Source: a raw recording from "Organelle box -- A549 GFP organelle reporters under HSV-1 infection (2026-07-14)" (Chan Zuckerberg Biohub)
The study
Live A549 human lung adenocarcinoma cells, each well carrying one GFP-tagged organelle marker, are left uninfected or given mCherry-tagged herpes simplex virus 1 (HSV-1) at MOI 3 and imaged by spinning-disk confocal.

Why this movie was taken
It is one of 32 infected fields (wells C1, D1) filmed with this marker, alongside 16 uninfected fields (A1, B1), in a survey of organelles during infection. It was not chosen for what it shows and may be uneventful. Four panels of one field: top left, GFP-NCLN (endoplasmic reticulum marker), maximum projection that may not span the whole cell depth; top right, label-free phase, one plane; bottom left, viral mCherry, which fills infected cells, one plane; bottom right, Hoechst (DNA), one plane. Seven frames, at 0, 3, 6, 9, 12, 15 and 18 h after virus addition; 0.351 µm per pixel. Cells can move, divide or detach unseen between frames. Fluorescence is reduced in size and shown at gamma 0.7 with fixed contrast; the brightest parts can saturate. Bleaching, drift and focus are uncorrected. Fields of one well may overlap and are not independent replicates.

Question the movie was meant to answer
Do the ER reporter, cell shape, viral mCherry signal and nuclear DNA stain change over 18 h after virus addition, and if so, when and in which cells?

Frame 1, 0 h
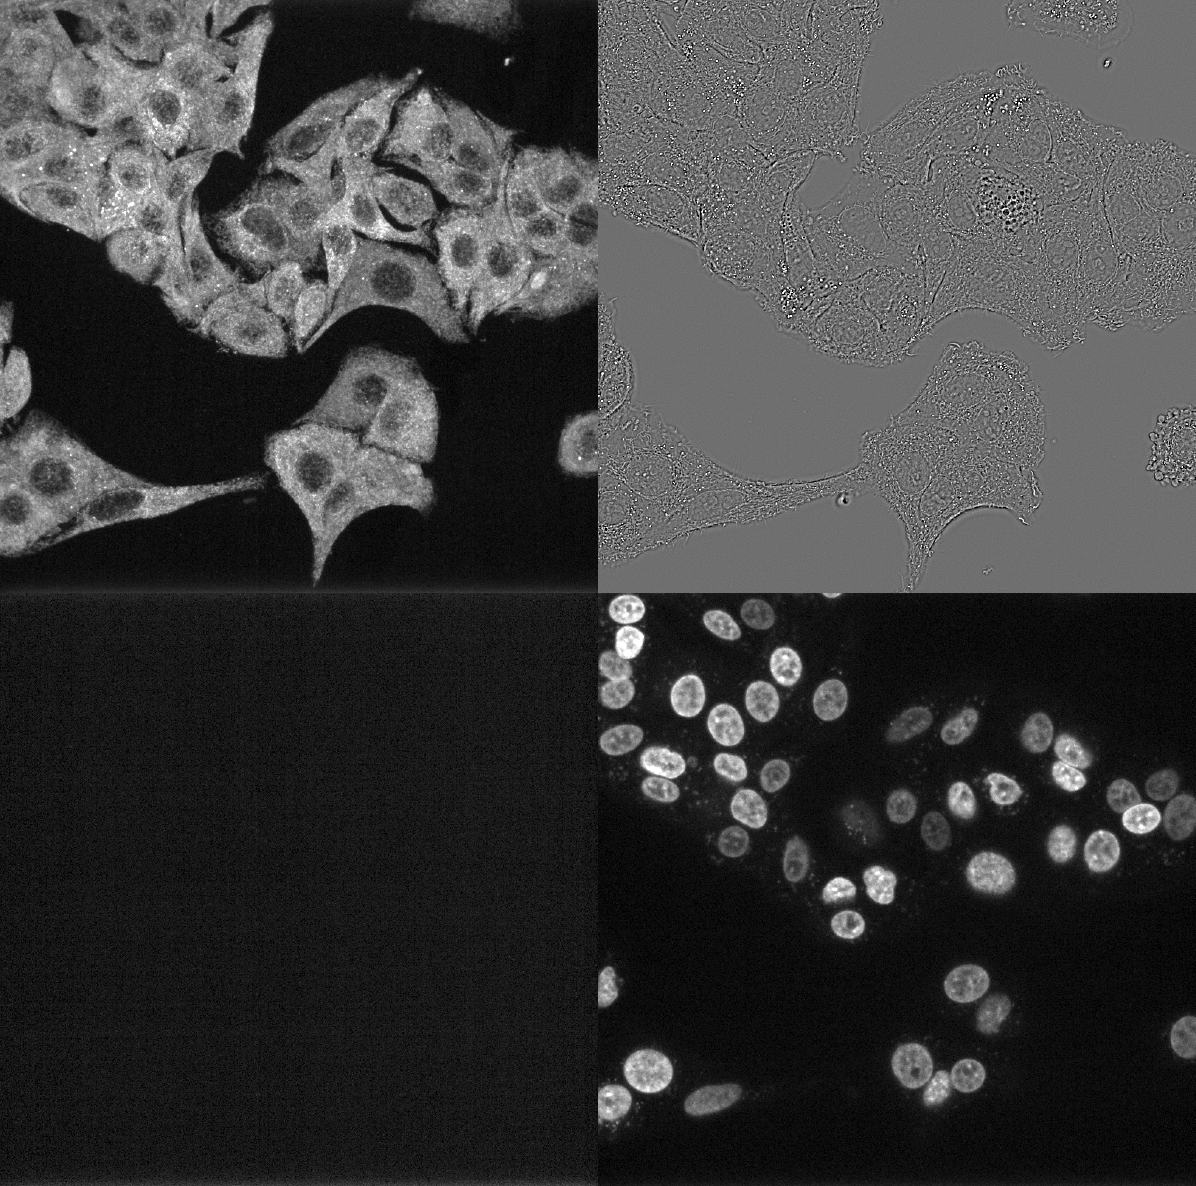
These A549 cells are lung epithelial tumour cells growing as cohesive islands, and GFP-NCLN marks their endoplasmic reticulum. NCLN (nicalin) is an ER membrane protein known from other work to help multi-spanning proteins insert into the membrane. The ER is continuous with the nuclear envelope, so it borders the compartment HSV-1 takes over. The virus delivers its DNA through nuclear pores, replicates it in the nucleus, and depends on the ER to make its envelope glycoproteins. The experiment asks whether ER, cell shape and chromatin change as viral mCherry accumulates.

At virus addition the cells look uninfected. None has mCherry above background, as expected before viral genes are expressed, though this cannot show which cells virus has reached. The ER fills the cytoplasm out to the thin margins and surrounds nuclei that largely exclude it; a few cells carry brighter puncta, so some variation predates infection. Most cells are flat, and those at island edges stretch into tapered processes, implying firm adhesion. Most nuclei are smooth ovals with textured chromatin and dark gaps, probably nucleoli; their differing brightness may reflect DNA content, compaction or focal height. One cell at the right margin is already compact and knobbly, and a cluster of vesicles or droplets sits within the central island, so neither should later be credited to the virus.

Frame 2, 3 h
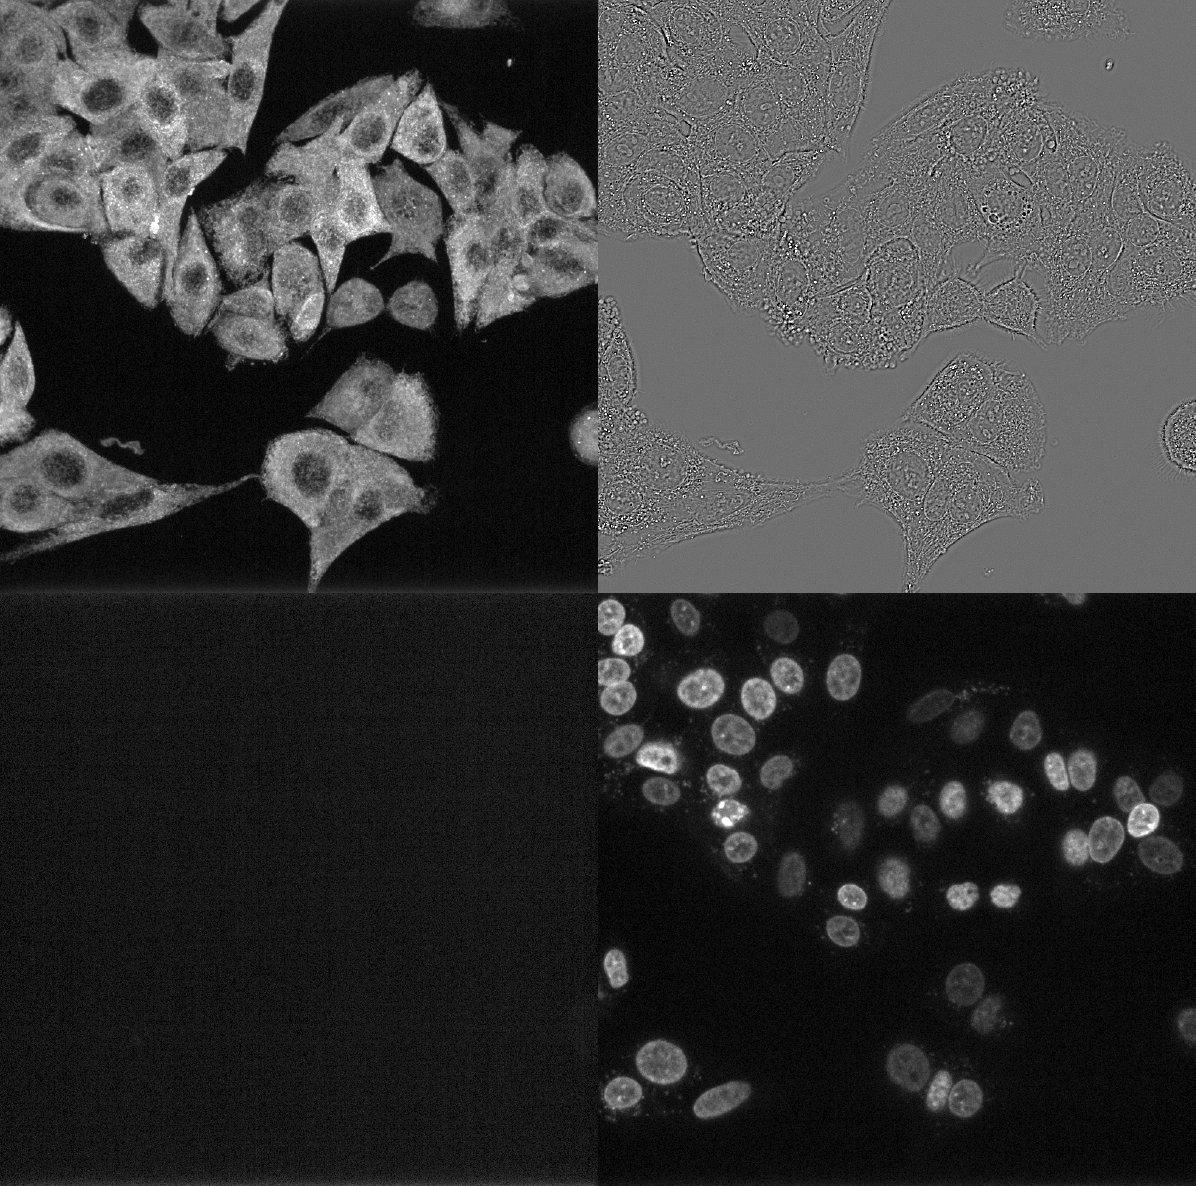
The cells are still behaving mostly like a growing, motile epithelium. Viral mCherry is absent from almost all of them, but the compact cell at the right margin now sits just above background, so viral gene expression has probably begun there. Virus may already have entered other cells, because reporter protein must be made and mature before it shows. The large cell at the lower edge of the central island very probably divided between frames: its broad nucleus is replaced by two small, neighbouring cells, each filled with ER and holding a compact, lumpy nucleus, as expected of daughters re-forming nuclei in early G1. Fine fibres beside them resemble adhesions left as the parent rounded.

In the left island, one previously oval nucleus is now shrunken, with intensely bright chromatin clumps and concentrated ER signal nearby. That cell is probably dying, but it has no mCherry, so the virus cannot be blamed. Many other nuclei are only dimmer, which bleaching or focus could explain.

The faintly positive right-margin cell has changed from knobbly to smooth in outline, so its surface state was reversible, and the central vesicle cluster has thinned. Most cells keep an extended ER around ER-poor nuclei.

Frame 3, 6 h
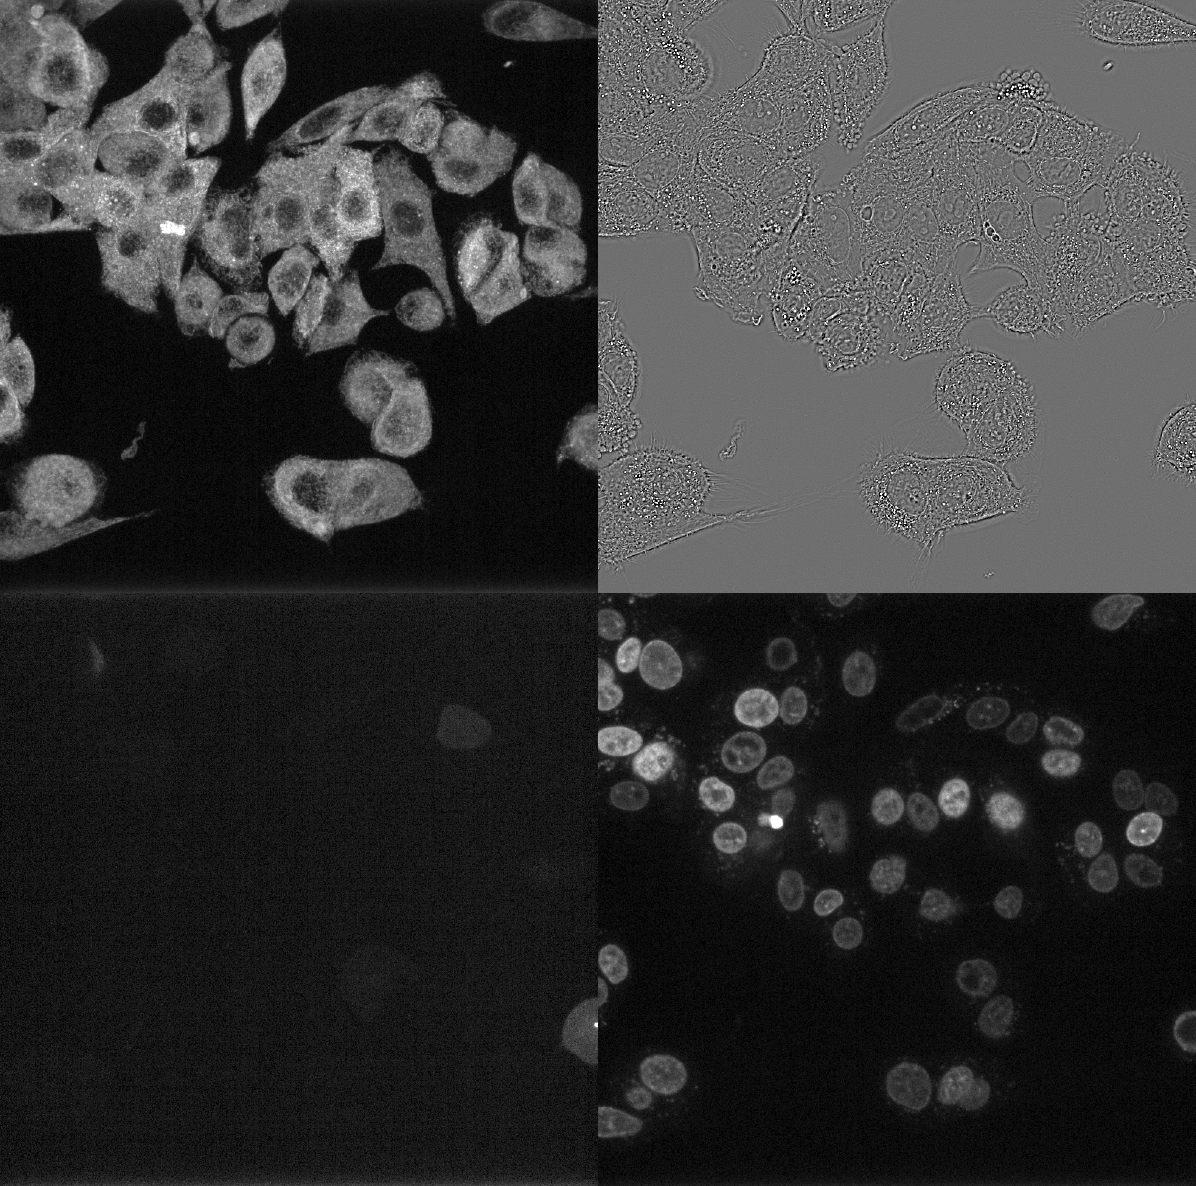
Viral gene expression has now become clearly detectable in a minority of cells. mCherry fills the compact cell at the right margin, and shows in a narrow strip of a left-island cell and in a cell at the upper right of the central island, with fainter traces in one of the pair below that island, another left-island cell and the right cluster. Staggered onset probably reflects differences in virus dose, entry time or cell state; in other work HSV-1 expression onset varied by more than 3 h between cells [PMC5671993]. Dark cells may still be infected. In the right-margin cell, and in the faint left-island cell, DNA stain now outlines the nuclear rim around a dim interior. HSV-1 replication compartments are known to push chromatin outward this way [PMC6832731], although focus could contribute.

Many cells have also pulled in. The lower-left group and the cells below the central island lost tapered processes and rounded, leaving retraction fibres, and cells now cover about 46% of the field instead of 53%. Most of these cells lack mCherry, yet uninfected fields grow fuller over the same hours, so an early effect of the virus or its inoculum is likely. Their ER compacts with the cell body without obvious fragmentation.

The dying left-island cell has collapsed to a dense DNA remnant with bright ER-reporter material, still without mCherry. One presumed daughter has respread; its sister remains round.

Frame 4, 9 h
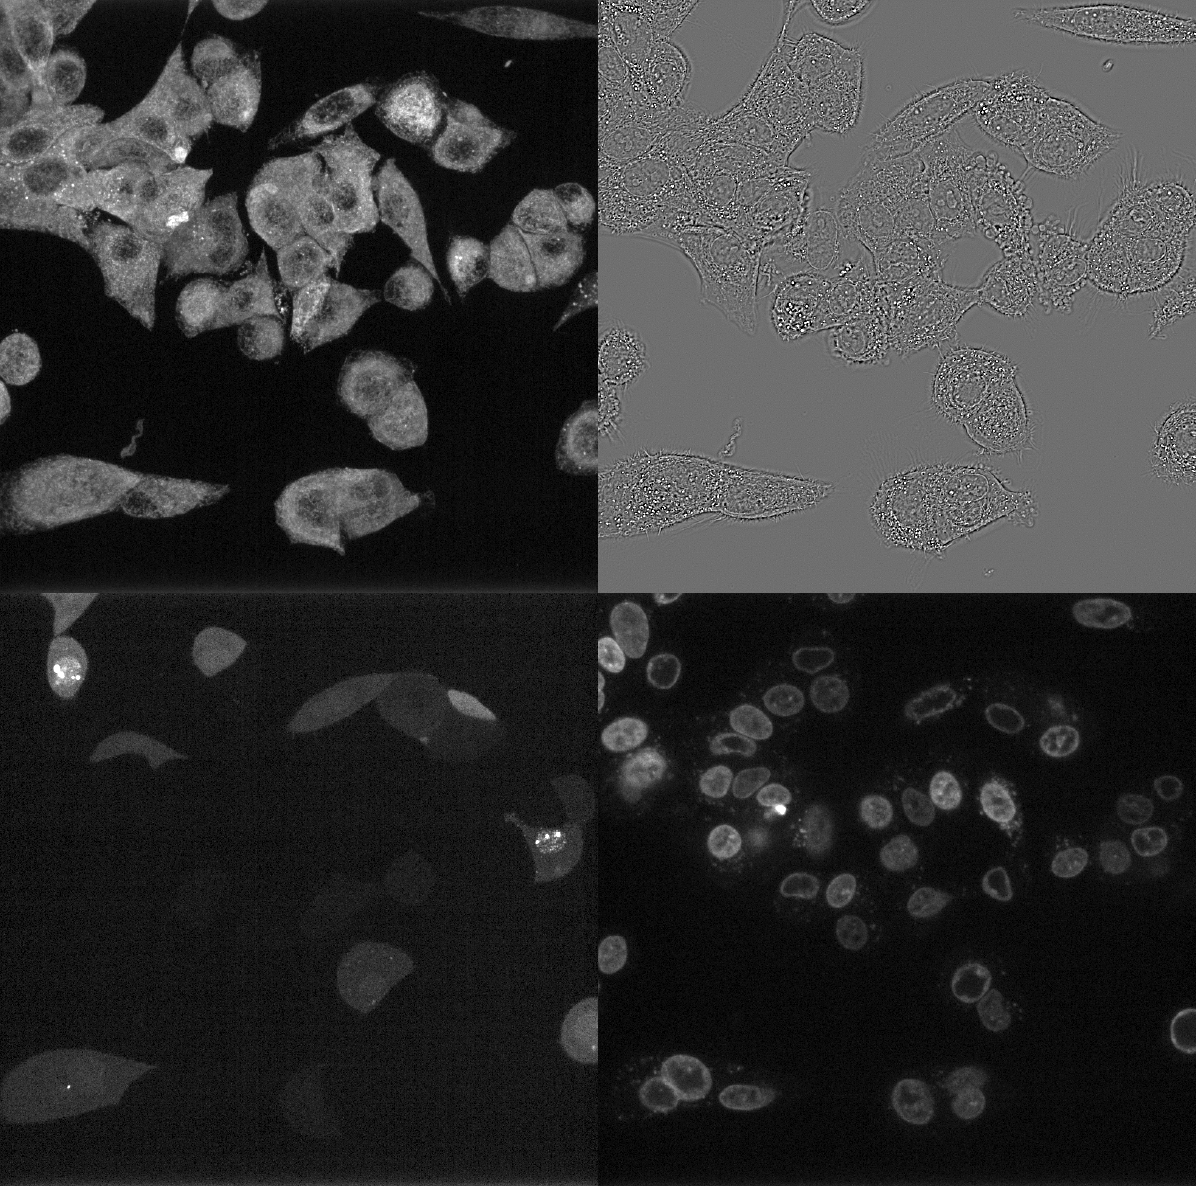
Infection has moved from a few cells to about sixteen mCherry-positive cells, several of them still faint, so expression is strongly staggered. The upper cell of the pair below the central island and the right-margin cell have brightened, supporting their earlier signals. Both presumed daughters of the early division turn faintly positive together, which fits one infected parent or two similarly exposed sisters.

Chromatin is changing alongside viral expression: most positive cells now have a thin DNA rim around a dim nuclear interior, while most dark cells keep filled, textured nuclei. This recurrence makes focus a weaker explanation and favours expanding viral replication compartments pushing host chromatin outward. Two positive cells also carry bright mCherry puncta overlapping the nucleus; whether these are viral assemblies or aggregates is unknown.

The ER mostly remains continuous. It is brighter and granular in one positive cell at the top of the central island, though rounding could thicken the projected signal. Shape is less predictive: the rounded lower-left cell has elongated while becoming positive, whereas a dark cell beside the right cluster has contracted and looks blebbed.

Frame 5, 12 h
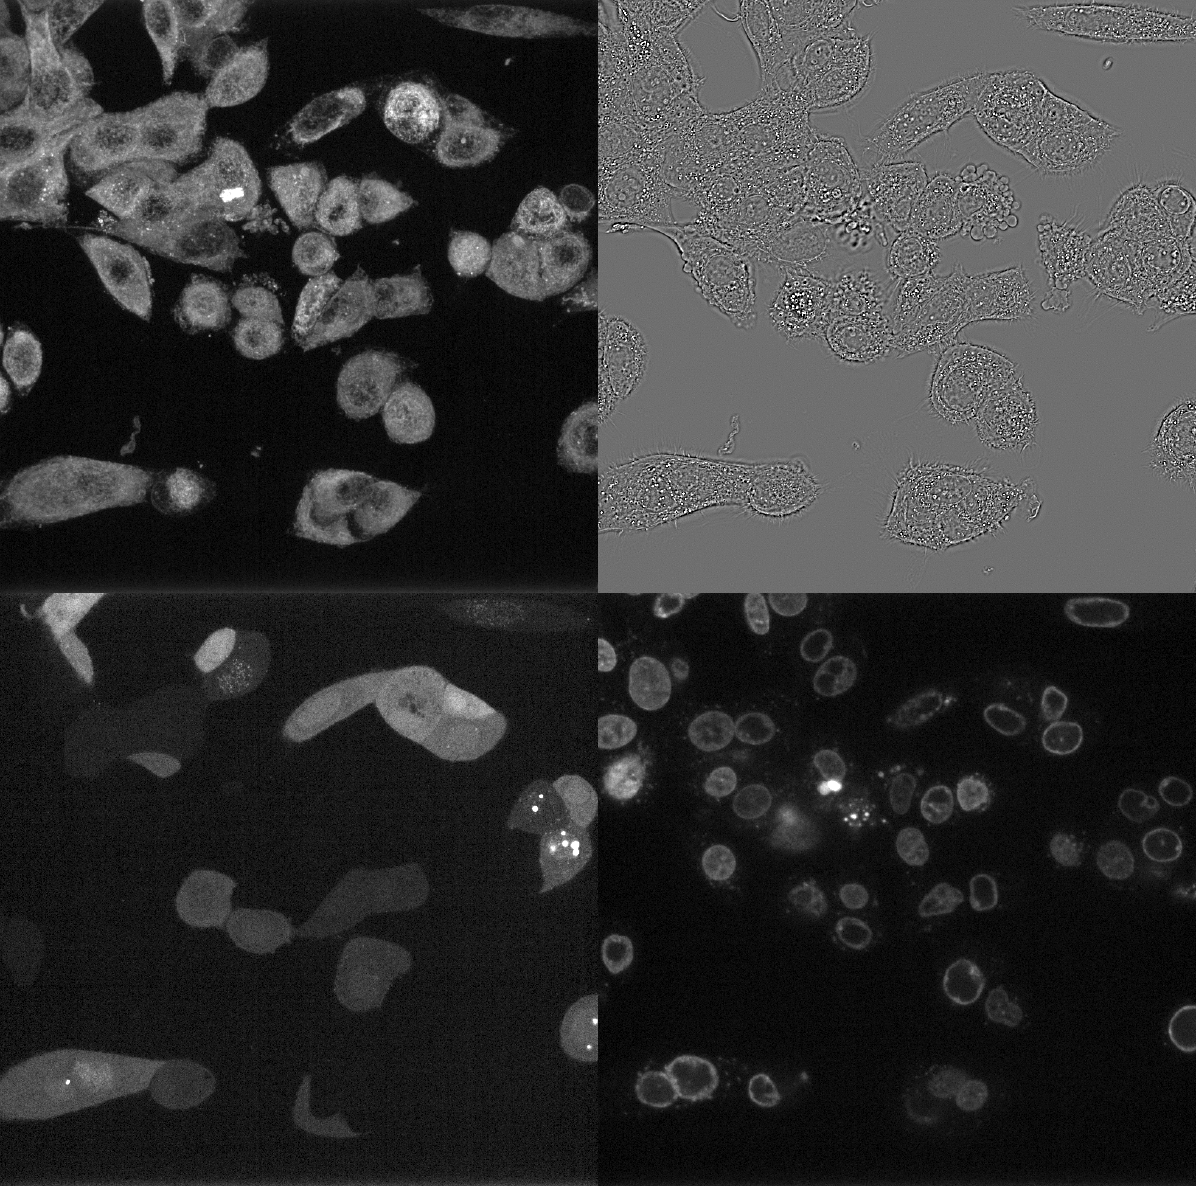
Viral expression is intensifying in cells already positive and appearing in others, now around twenty-five. The group at the top of the central island brightened strongly, and DNA rims around dim interiors became more common: most positive nuclei have one, few dark nuclei do. In the elongated cell at the top right margin, a filled nucleus became rimmed while mCherry is still weak, so chromatin displacement need not await strong reporter signal; replication compartments probably drive it. In the right cluster, the many small mCherry specks over one nucleus have given way to a few larger foci.

The ER is now changing in some infected cells. In the granular cell noted earlier, NCLN signal packs into a ball over and beside the nucleus, and in its elongated neighbour it stays with the nucleus, while cytoplasm extends beyond it in both. The tapered lower-left cell has rounded, become positive and gathered its ER to one side of its nucleus. Rounding alone could contribute through thickness.

The central island has split into compact cells. Beside it, one cell fragmented into vesicles and DNA beads, which suggests apoptosis. Another blebs extensively but keeps an intact, filled nucleus, so its blebbing may be a contractile or stress response rather than death. Neither shows clear mCherry, leaving undetected infection, neighbour effects or an unrelated cause possible.

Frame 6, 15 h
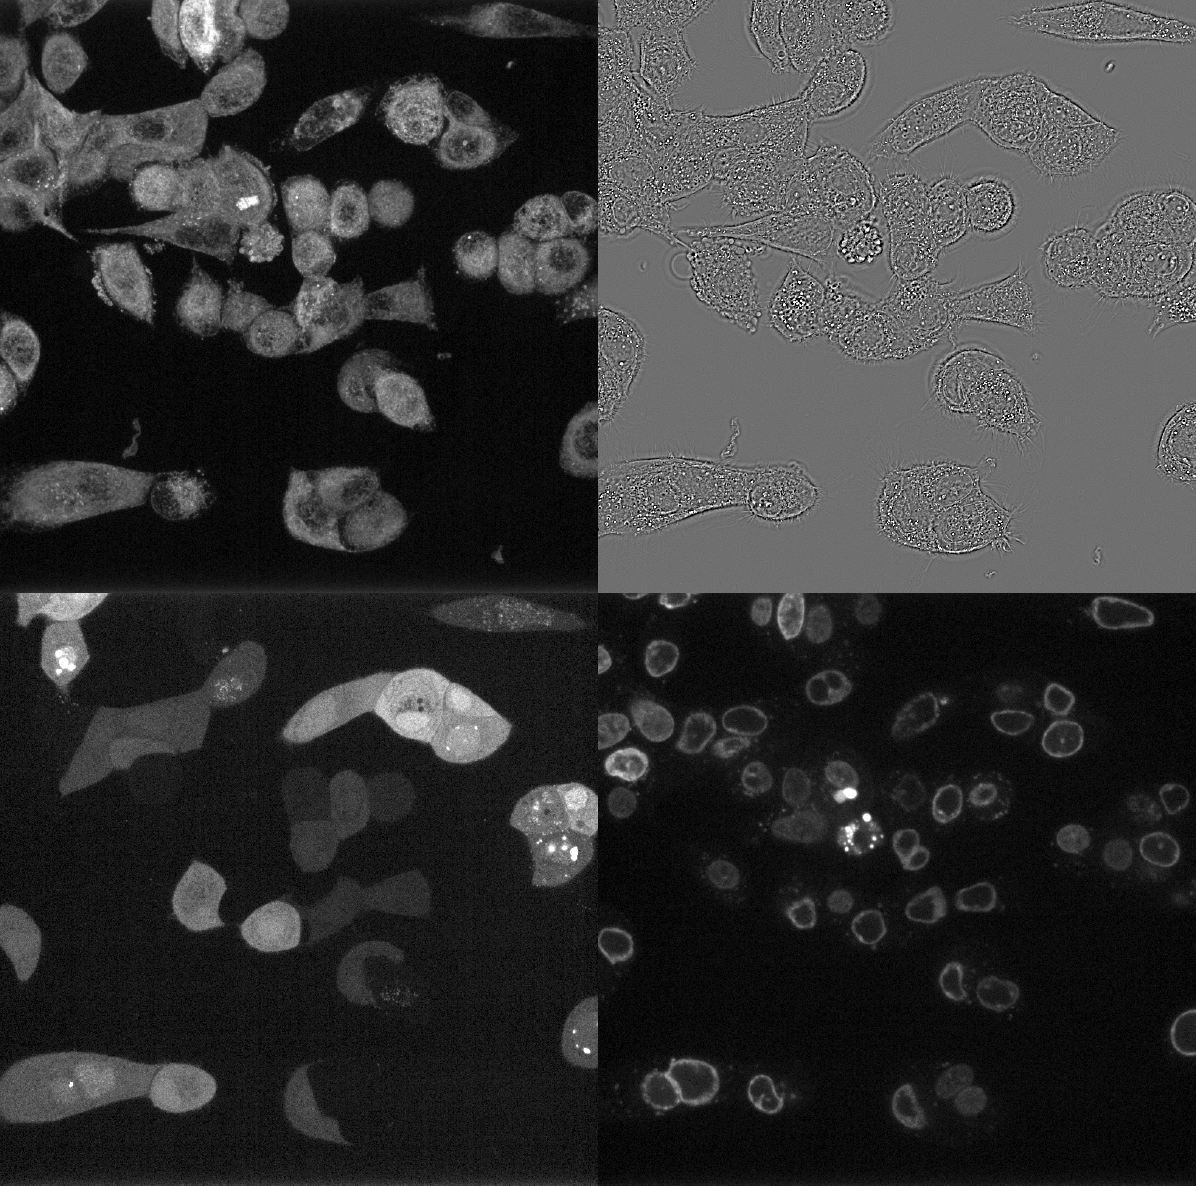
Infection is advancing as late starters switch on viral expression. Four contacting cells left from the middle of the central island become weakly mCherry-positive, suggesting similar infection timing; secondary spread is possible but untested. One is the cell that was blebbing: it is now smooth and round with a rimmed nucleus, so the blebbing was reversible and not the end of that cell. The fragmented cell nearby remains a knobbly body with DNA beads and no clear mCherry, consistent with death.

Chromatin continues to track infection cell by cell. In the lower clump, the positive cell has a rimmed, indented nucleus, while its two dark companions keep filled nuclei. In the pair above, the later cell gains a DNA rim with only faint mCherry specks, again placing chromatin displacement before strong diffuse signal. Large puncta are again visible over a rimmed nucleus at the upper left, where a cell carried them at 9 h, so they are probably lasting structures; their nature is unknown.

The ER responds unevenly: the small lower-left cell's compact NCLN mass has loosened into granules and strands as mCherry rises and its rimmed nucleus folds deeply, yet its elongated positive neighbour keeps a widespread ER. The bright positive cell at the top of the left island is missing from the mCherry plane; a change of height, movement or detachment could explain this.

